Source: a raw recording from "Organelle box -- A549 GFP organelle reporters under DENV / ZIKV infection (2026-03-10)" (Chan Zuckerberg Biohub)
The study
Live A549 human lung adenocarcinoma cells, each well carrying one GFP-tagged organelle marker (NPM1, H2BC21, ACTB, SLC3A2 or G3BP1), were imaged in 3D every 6 hours on a spinning-disk confocal in two uninfected wells, a Dengue virus well and a Zika virus well.

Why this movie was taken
It is one of 16 fields from Zika well D1 with the NPM1 marker, part of a collection following organelles during infection; 8 Dengue and 32 uninfected fields share the marker. It was not chosen for what it shows. Left panel: GFP-tagged NPM1, a nucleolus marker, as the archive's maximum projection, which may not span the whole cell depth (gamma 0.7, fixed contrast; the brightest parts can saturate). Right panel: label-free phase reconstructed from brightfield, one plane, same field. There are 4 frames, at 0, 6, 12 and 18 h after the first; filming began a few hours after virus was added, dose not given. Scale 0.353 µm per pixel. No channel reports which cells are infected. Cells can move, divide or detach unseen between frames. No correction for bleaching, drift or focus.

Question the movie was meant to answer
Do the NPM1 signal, the nuclei, and the shape and number of cells change over 18 h in a Zika virus-treated well, and if so, how?

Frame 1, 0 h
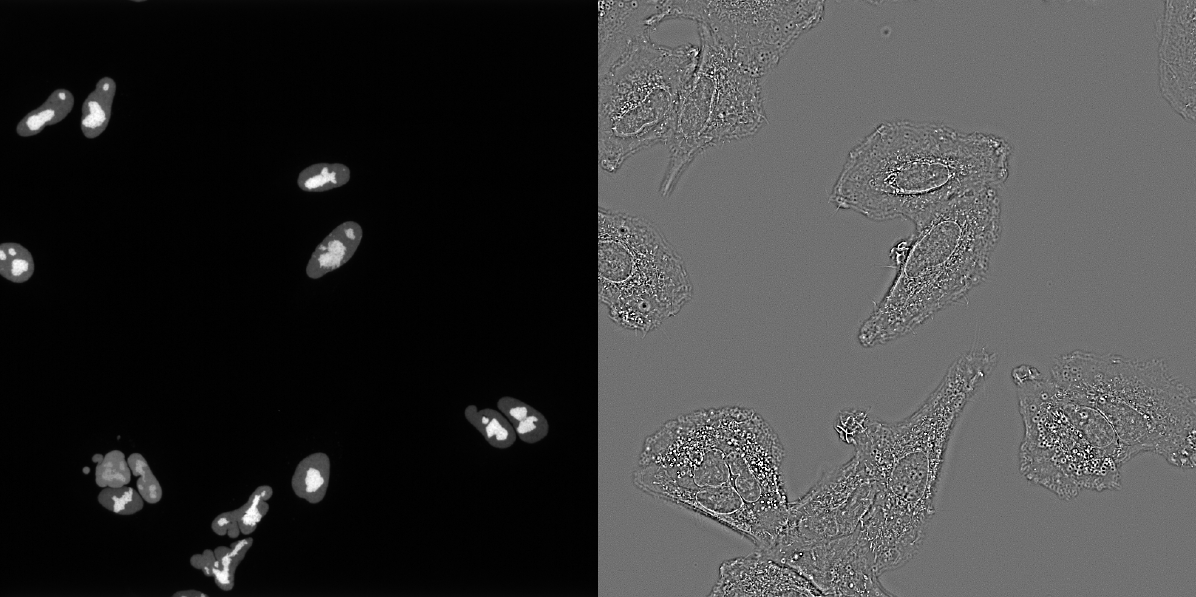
These A549 cells are adherent epithelial tumour cells. Their nucleoli transcribe rRNA and assemble ribosomal subunits, and NPM1 concentrates in the outer granular component, where it condenses with rRNA and ribosomal proteins while a smaller pool stays in the nucleoplasm. Zika virus replicates on ER membranes in the cytoplasm, but in other work flavivirus capsid protein also enters nucleoli. The series can therefore test whether NPM1 distribution, nuclear form and cell survival shift as infection time passes.

A few hours after virus addition, most nuclei keep NPM1 in compact, often irregular nucleoli above a dim nucleoplasm, consistent with preserved nucleolar organization. The sparse cells are mostly flat and spread, with granular cytoplasm and no widespread rounding.

Several nuclei are already abnormal. One large cell apparently holds three nuclei plus small NPM1-containing bodies that look like micronuclei; two of the three have a brighter nucleoplasm and weaker nucleoli, so more of their NPM1 is probably dispersed. Nearby nuclei are deeply lobed. Failed cytokinesis or chromosome missegregation, common in aneuploid tumour lines, could explain these shapes. They may predate infection, and nothing here identifies infected cells, so they are a baseline to follow rather than a Zika effect.

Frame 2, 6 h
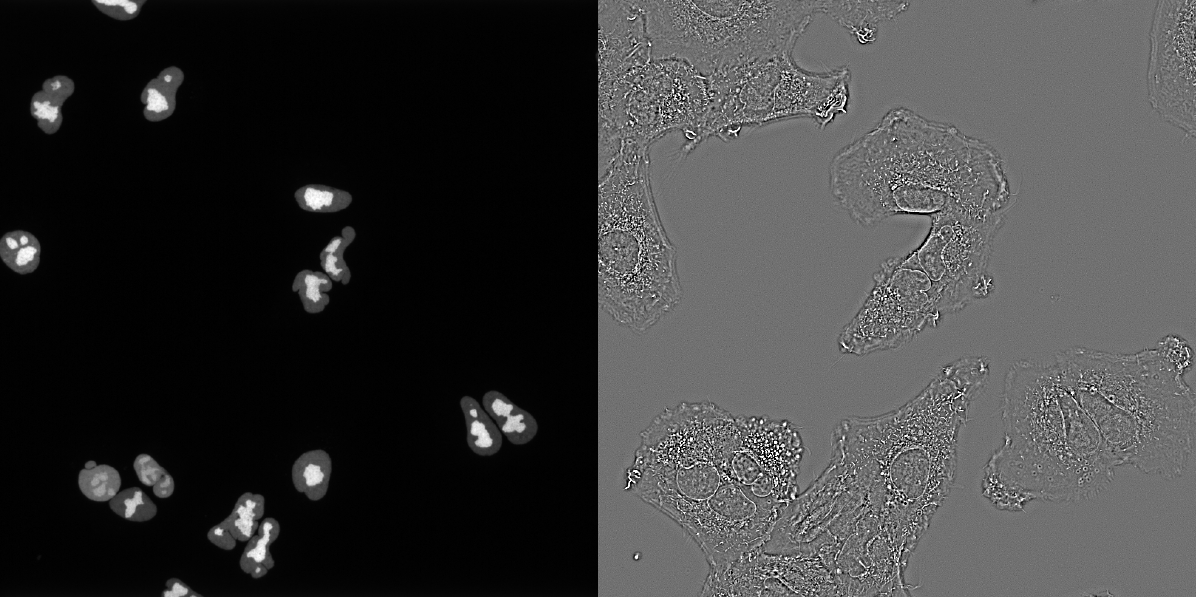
The cells are still cycling and moving, with no field-wide nucleolar disruption. In the central pair, the lower cell has probably divided: its single elongated nucleus of about 240 µm² has been replaced by two lobed nuclei of about 150-160 µm² each, although phase does not yet clearly show a border between them. Each has concentrated NPM1 in a nucleolus, so ribosome-producing compartments have probably reassembled after mitosis. The parent's ragged, dimmer nucleolus at 0 h might have reflected preparation for division, but mitosis itself fell between frames, and nuclear splitting without cell division remains possible.

The two deeply lobed nuclei near the three-nucleus cluster have become somewhat rounder and less folded, but their combined area has not grown. The envelope is therefore reshaping rather than expanding, probably as forces from the cytoskeleton and neighbouring cells change. An upper-left nucleus has instead become more indented, perhaps as its cell reshaped while migrating.

In the apparently trinucleate cell, two nuclei still show weak nucleolar NPM1 against a bright nucleoplasm and one keeps a strong, compact nucleolus. The indented nucleus has moved away from the round one, their centres now about 19 µm apart instead of 12, and coarse vesicles crowd around it in a bulge of cytoplasm. These could be two or three closely joined cells rather than one, so the different NPM1 patterns may be differences between cells; infection cannot be judged. The vesicles could reflect stress or normal trafficking.

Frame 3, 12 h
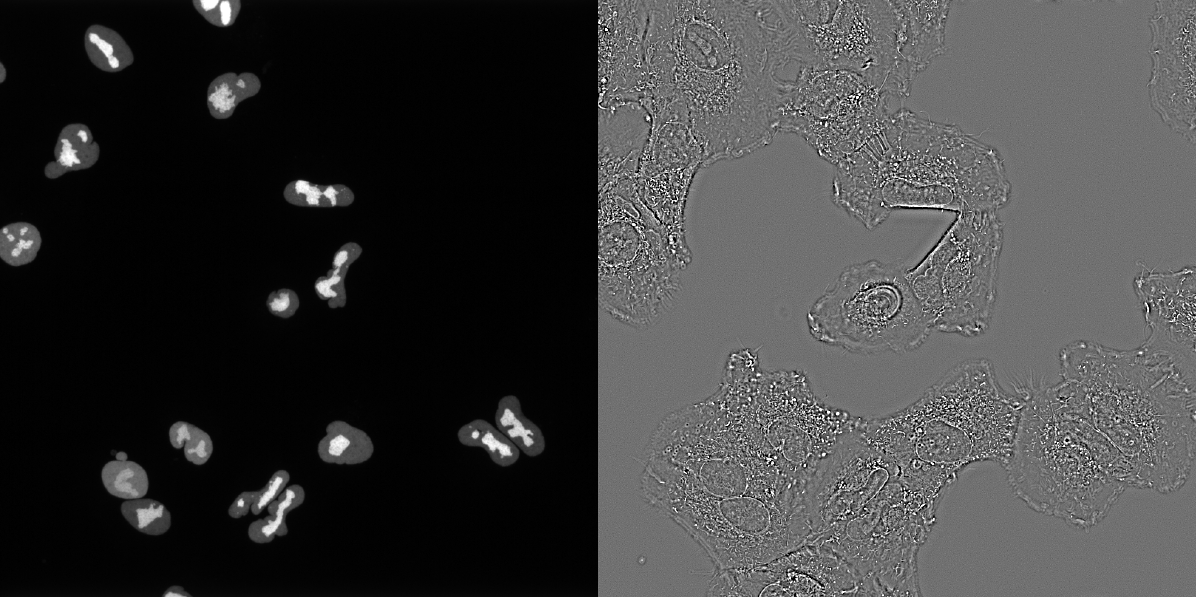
The population is still migrating and remodelling without a field-wide loss of nucleolar NPM1. Cells have closed gaps around the three-nucleus cluster, and more nuclei now occupy the upper-left group, through migration or unseen division.

The central daughters are now visibly separate cells, which strengthens the case that their parent divided. They are also diverging: one nucleus has stretched and grown to about 190 µm², while its sister's has shrunk from about 160 to 95 µm² and is round. The small nucleus sits in a cell whose centre looks thicker but which is still ringed by a spread margin. NPM1 remains nucleolar there, arguing against mid-mitosis; reduced spreading tension, which lets a nucleus round up and project a smaller area, or early stress could explain it.

In the three-nucleus cluster, the round nucleus's patches have become one curved body, probably by nucleolar fusion, yet its nucleoplasm stays bright. The indented nucleus has moved farther off, about 27 µm from the round one, while the nucleus with the compact nucleolus stays against it. A far-left nucleus now has smaller, dimmer nucleolar pieces and a slightly brighter nucleoplasm, perhaps local NPM1 redistribution; stress, cell-cycle change or infection are possible.

The neighbouring lobed nuclei are narrow and deeply lobed again, and their nucleoli have lengthened with them. Reversible deformation, with the nucleolus following the shape of its nucleus, fits this best.

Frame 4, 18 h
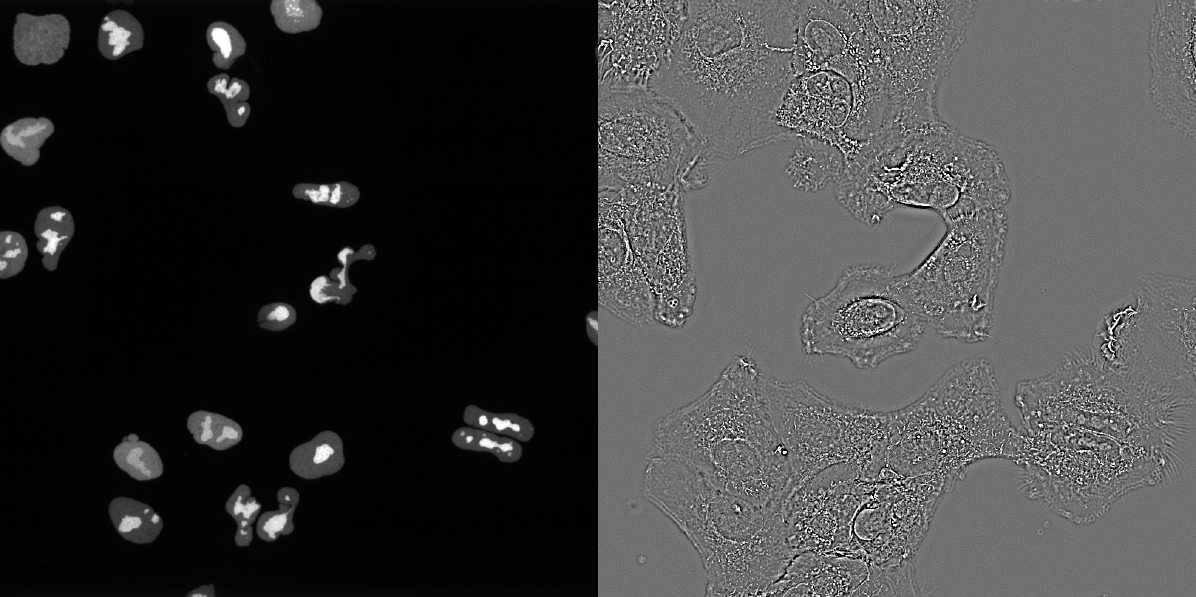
One cell has now spread its NPM1 evenly and another has a severely deformed nucleus. At upper left, NPM1 forms a uniform patch of about 330 µm², larger than any intact nucleus here and without nucleoli. Phase shows no nuclear outline inside it but dense granular cytoplasm, with fibres like retraction fibres starting close to the patch's edge. NPM1 therefore probably fills most of a compact cell body rather than one nucleus. Mitosis is the likely cause, since nucleoli disassemble and NPM1 escapes once the envelope opens; some retracted cells in uninfected wells also carry NPM1 throughout the cell. Chromosomes are not resolved, so nucleolar stress or infection is not excluded. Two other nuclei in the upper group have bright nucleoplasm and weaker nucleoli; arrivals and movement obscure their histories.

The stretched central daughter's nucleus now consists of lobes joined by narrow necks, with nucleolar NPM1 drawn into one neck. Cytoskeletal force on a weak envelope could do this. Its sister's nucleus is larger and oval with a compact nucleolus, weakening my early-stress idea. One of the lobed neighbours likewise has a nucleolus tapering into a thread through a neck.

In the three-nucleus cluster, the round nucleus and the one with a compact nucleolus have moved apart, and phase suggests borders between all three, so they probably lie in separate, adjoining cells. The indented nucleus has filled out; its nucleoli have grown brighter over the series while its nucleoplasm stays bright, a partial recovery of nucleolar concentration. Most cells remain attached with nucleolar NPM1, so even at 18 h there is no uniform response attributable to Zika.

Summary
NPM1 concentrates in the nucleolar granular component, where ribosomal subunits assemble, and exchanges with a nucleoplasmic pool. Its distribution therefore reports nucleolar organization, not infection.

At 0 h most A549 nuclei had compact nucleoli, but an apparently trinucleate cluster and its lobed neighbours were already abnormal. By 6 h a central cell had probably divided, both daughter nuclei having nucleolar NPM1, and by 12 h the daughters were separate cells. They diverged: one nucleus shrank to about 95 µm² and rounded at 12 h, then became larger and oval by 18 h, while its sister's stretched into narrow-necked lobes. The lobed neighbours became rounder at 6 h without growing and narrowed again by 12 h, favouring reversible deformation.

Cells migrated and the upper-left group gained nuclei by 12 and 18 h. At 18 h one compact cell there had NPM1 spread evenly with no nucleoli, probably in mitosis. The nuclei of the cluster had moved apart, two still with bright nucleoplasm, and apparent borders between them suggest separate, adjoining cells. Most cells stayed attached.

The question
The movie answers the descriptive question partly, but not whether Zika caused any change. Most nuclei kept nucleolar NPM1 in all four frames. NPM1 was weakly concentrated in two nuclei at 0 h; these remained so, though one partly recovered, and at 18 h two upper-group nuclei looked similar, but unseen arrivals prevent a firm trend. In other wells, three uninfected fields also contained nuclei with bright nucleoplasm and weak nucleoli, as well as dividing or retracted cells with NPM1 throughout, so neither is specific to infection. Deep nuclear lobing was commoner here than in those uninfected fields, but it was already present at 0 h and so cannot be tied to infection time. Nuclear shape changed strongly yet inconsistently, most clearly in the central daughters. Nuclei in view, including partly cropped ones, rose from about 14 to 21, counting the probable mitotic cell, through probable division and migration into the field. Cell shapes changed with migration, without widespread rounding or loss. Infected cells are not identified, and three control fields are too few for a comparison of rates.

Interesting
1. Adjacent nuclei in the cluster kept different NPM1 distributions for 18 h, while one of the two weak ones regained brighter nucleoli. Different DNA content, DNA damage, rRNA transcription or reporter level could explain this. I am confident of the difference but not that they ever shared cytoplasm; phase at 18 h suggests separate cells. Membrane and DNA labels, nascent rRNA labelling and γH2AX staining would test it.

2. The stretched daughter's nucleolus was drawn into a nuclear neck at 18 h, and a lobed neighbour's tapered into a thread through another, suggesting that nucleolar condensates deform with a mechanically constrained nucleus. The shape is clear; the force is a guess. Actin and lamin imaging, with myosin inhibition, could test it, and photobleaching would show whether NPM1 still exchanges.

3. The right-hand paired nuclei stayed closely apposed through all frames and lay parallel and elongated by 18 h. They may occupy a binucleate cell or two tightly joined cells whose cytoskeletons align. Persistent pairing is fairly certain if these are the same nuclei; the cause is not. A membrane marker and imaging every few minutes would distinguish these.

